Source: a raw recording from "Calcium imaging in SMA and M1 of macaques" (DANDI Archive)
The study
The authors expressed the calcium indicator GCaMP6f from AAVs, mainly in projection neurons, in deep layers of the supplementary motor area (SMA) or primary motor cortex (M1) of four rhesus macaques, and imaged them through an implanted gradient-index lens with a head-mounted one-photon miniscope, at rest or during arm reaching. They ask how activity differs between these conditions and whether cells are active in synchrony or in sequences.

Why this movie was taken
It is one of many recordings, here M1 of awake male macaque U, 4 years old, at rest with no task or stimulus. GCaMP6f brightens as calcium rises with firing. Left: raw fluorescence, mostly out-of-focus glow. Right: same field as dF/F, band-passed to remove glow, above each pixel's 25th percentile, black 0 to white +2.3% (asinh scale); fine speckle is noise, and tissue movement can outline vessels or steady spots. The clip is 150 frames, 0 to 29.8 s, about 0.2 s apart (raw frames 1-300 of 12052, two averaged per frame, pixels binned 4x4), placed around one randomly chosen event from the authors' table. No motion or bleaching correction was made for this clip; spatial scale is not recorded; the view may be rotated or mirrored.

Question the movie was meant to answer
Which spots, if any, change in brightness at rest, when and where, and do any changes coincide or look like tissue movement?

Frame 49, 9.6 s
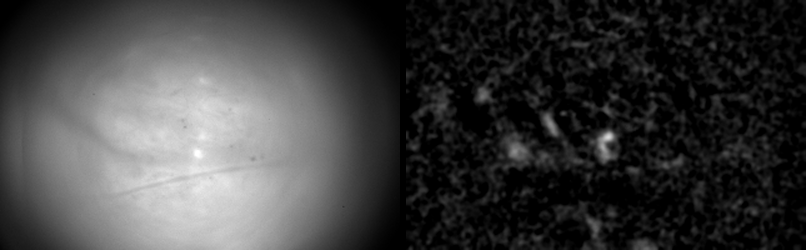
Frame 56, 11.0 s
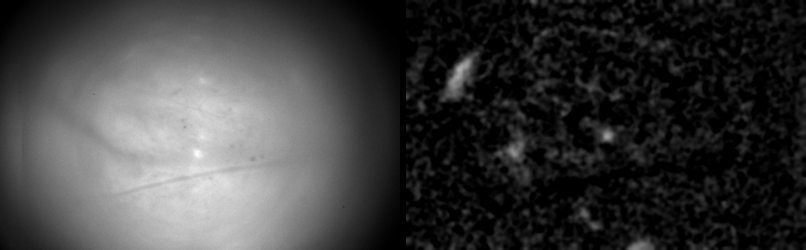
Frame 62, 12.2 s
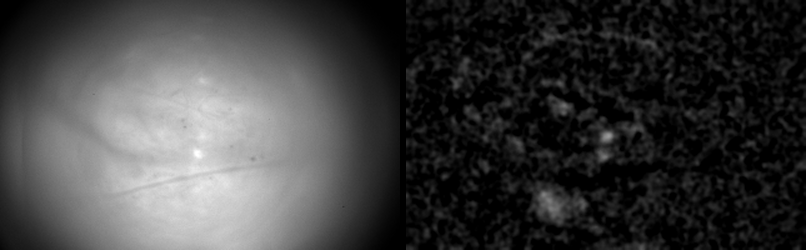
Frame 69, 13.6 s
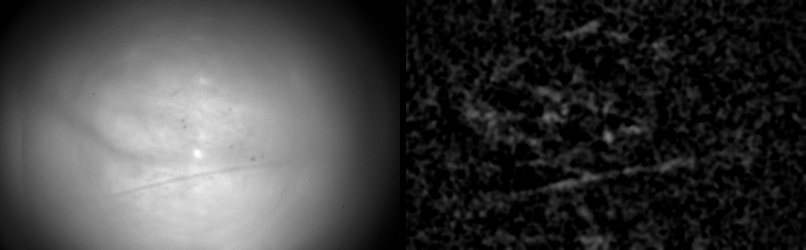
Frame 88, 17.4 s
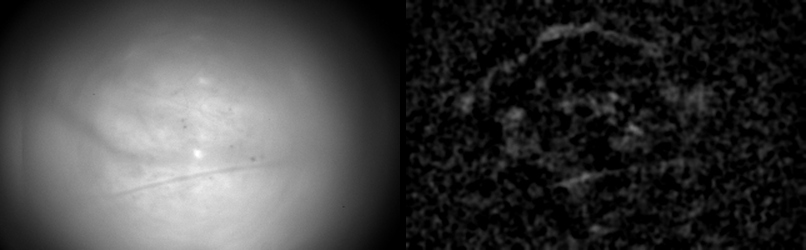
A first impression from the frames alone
The central soma and the oblique-vessel patch brighten together repeatedly. Seen: the two are bright in the same frame at 9.6 s, 16.0 s and 23.2 s, and both are weak at 23.8 s. The notes treat the patch as vascular and do not report the soma at 16.0 s. The patch also appears at 11.0 s without the soma, and the soma stays bright after 25.4 s without the patch, so the link is partial. Inference: either the patch is an out-of-focus cell sharing input with the soma, or one change in blood absorption or focus affects both, since the vessel runs toward the soma. The second reading would weaken the claim that the soma's brief early flashes are firing. It would not affect the later plateau as directly.

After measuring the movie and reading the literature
Neuron and vessel patch: no repeated link shown
In resting monkey motor cortex, a neuron and a patch on a nearby blood vessel look bright together at three moments, but over the half-minute clip they coincide no more often than chance, and the few shared frames fall when the whole image was bright.

The decisive test, coincidence over all 12,052 raw frames with vessel absorption removed, cannot be run here; only 30 s are available. Within that clip the claim of repeated joint brightening fails.

A lower central neuron and a patch on an oblique blood vessel are both raised at 3 of 3 named moments: 9.6, 16.0 and 23.2 s. But the first 24 s hold seven soma peaks and nine patch peaks. One of 7 soma peaks falls within a frame of a patch peak, where 1.6 would by chance; 3 of 7 within two frames, where 2.45 would. The brightest frames overlap no more than chance at any of three thresholds, though the strictest leans upward (3 against 1.2, p=0.10). With slow trends removed the two traces are uncorrelated (r=0.07, p=0.33), with or without motion correction. Shared pulses of 60 display units would have been found in 95% of simulations, of 20 units in only 30%. At 16.0 s the patch had already peaked 0.6 s earlier with the soma dark, and the image was blurred.

Results against a pure-chance reading come from a check run after the first draft. The coincident frames lie on moments when the rest of the field was bright (mean z 0.95, p=0.008, frames selected after the fact). Patch peaks do too (p=0.017); the seven soma peaks do not (p=0.58). The soma follows vertical image shift (r=0.36), and in 5 of 20 bright frames it loses over half its displayed signal in one frame, as the patch does in 4 of 24; the neighbouring upper neuron does so in 0 of 37. So the soma's early flashes are not secure evidence of firing, and the reader's worry about a common optical change remains possible at about 22%. Against it, the soma is unrelated to sharpness, static spots or vessel segments. Its late plateau from 24 s was not tested for this.

The patch's location and its sharing with the adjoining vessel segment (r=0.52) suggest a vascular or local-motion source; that cause is inferred. The display baseline, band-pass filter, two-frame averaging, asinh scale and uncorrected motion could each create or sharpen such flashes, and the soma core is clipped in the raw panel. Choosing stills could have produced the apparent pairing.

The source paper studies pairs of accepted cells and rejects vessel-like profiles. The nearest mechanism opened is haemodynamic occlusion in mouse cortex, PMC12119086. Neither of two other movies of this animal shows this field. Nothing new remains.

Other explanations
1) A shared optical change (blood absorption, focus or motion) contributes to both in some frames: about 22%. For: global-brightness result above; patch-global r=0.40 and soma-global 0.23 in right panel (frames 1-120 for patch, 46-120 for soma); with the global trace taken away from both spots, 0.32 for patch and 0.06 for soma in frames 1-120, 0.23 and 0.26 in 46-120; soma follows vertical image shift (r=0.36 in frames 1-120, 0.32 in 46-120); motion+global terms explain 37-44% of soma variance in frames 46-120, 8-11% in 1-120; frame 81 is blurred (sharpness z=-2.2). Against: no overall coupling; soma unrelated to sharpness, a static spot, a dark dot or thin-vessel contrast (|r|<=0.10) or to nine vessel/off-vessel spots (|r|<=0.09). 2) Patch is an out-of-focus neuron with shared input: about 4%. For: rounded; 23.0-23.8 s event lasts about 1 s. Against: 1 of 7 coincidence, vessel-following footprint. 3) Weak or rare coupling below detection in 30 s: about 4%.

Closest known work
PMC12192352 (opened, passages): same dataset; cell-cell coactivation, with vessel-like profiles rejected; no soma-vessel pair in passages read. PMC12119086 (opened, passages; nearest for mechanism): in GFP-expressing mouse cortex, haemodynamic occlusion gives activity-like changes, and vessel deformation displaces nearby cells. Same kind of confound; species, optics and question differ. Nothing is left as new. PMC7384547 and PMC8329299: not opened, abstracts only (curation of one-photon footprints; commentary on macaque motor cortex imaging).

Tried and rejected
Coupling after regressing motion and global light: residual r=0.02 (frames 1-120), -0.03 (46-120), -0.25 to -0.27 over the whole clip, which is driven the other way by the late soma plateau. First differences and lags of +/-4 frames: |r|<=0.18. Rigid shift as the patch's cause: R2 0.06-0.19, so non-rigid or vascular change is inferred. Unmasked fit of the soma dropped because of clipping. My earlier reading that the soma's flashes are cleanly local brightening is withdrawn: masked flux rises 18%, 10% and 14% above the clip median at frames 48, 81, 117 with little displacement, but vertical shift (r=0.36), abrupt drops (5 of 20) and slight broadening (r=0.45) speak against certainty. Not run: the full 12052-frame coincidence test, non-rigid registration, an absorption-only channel.

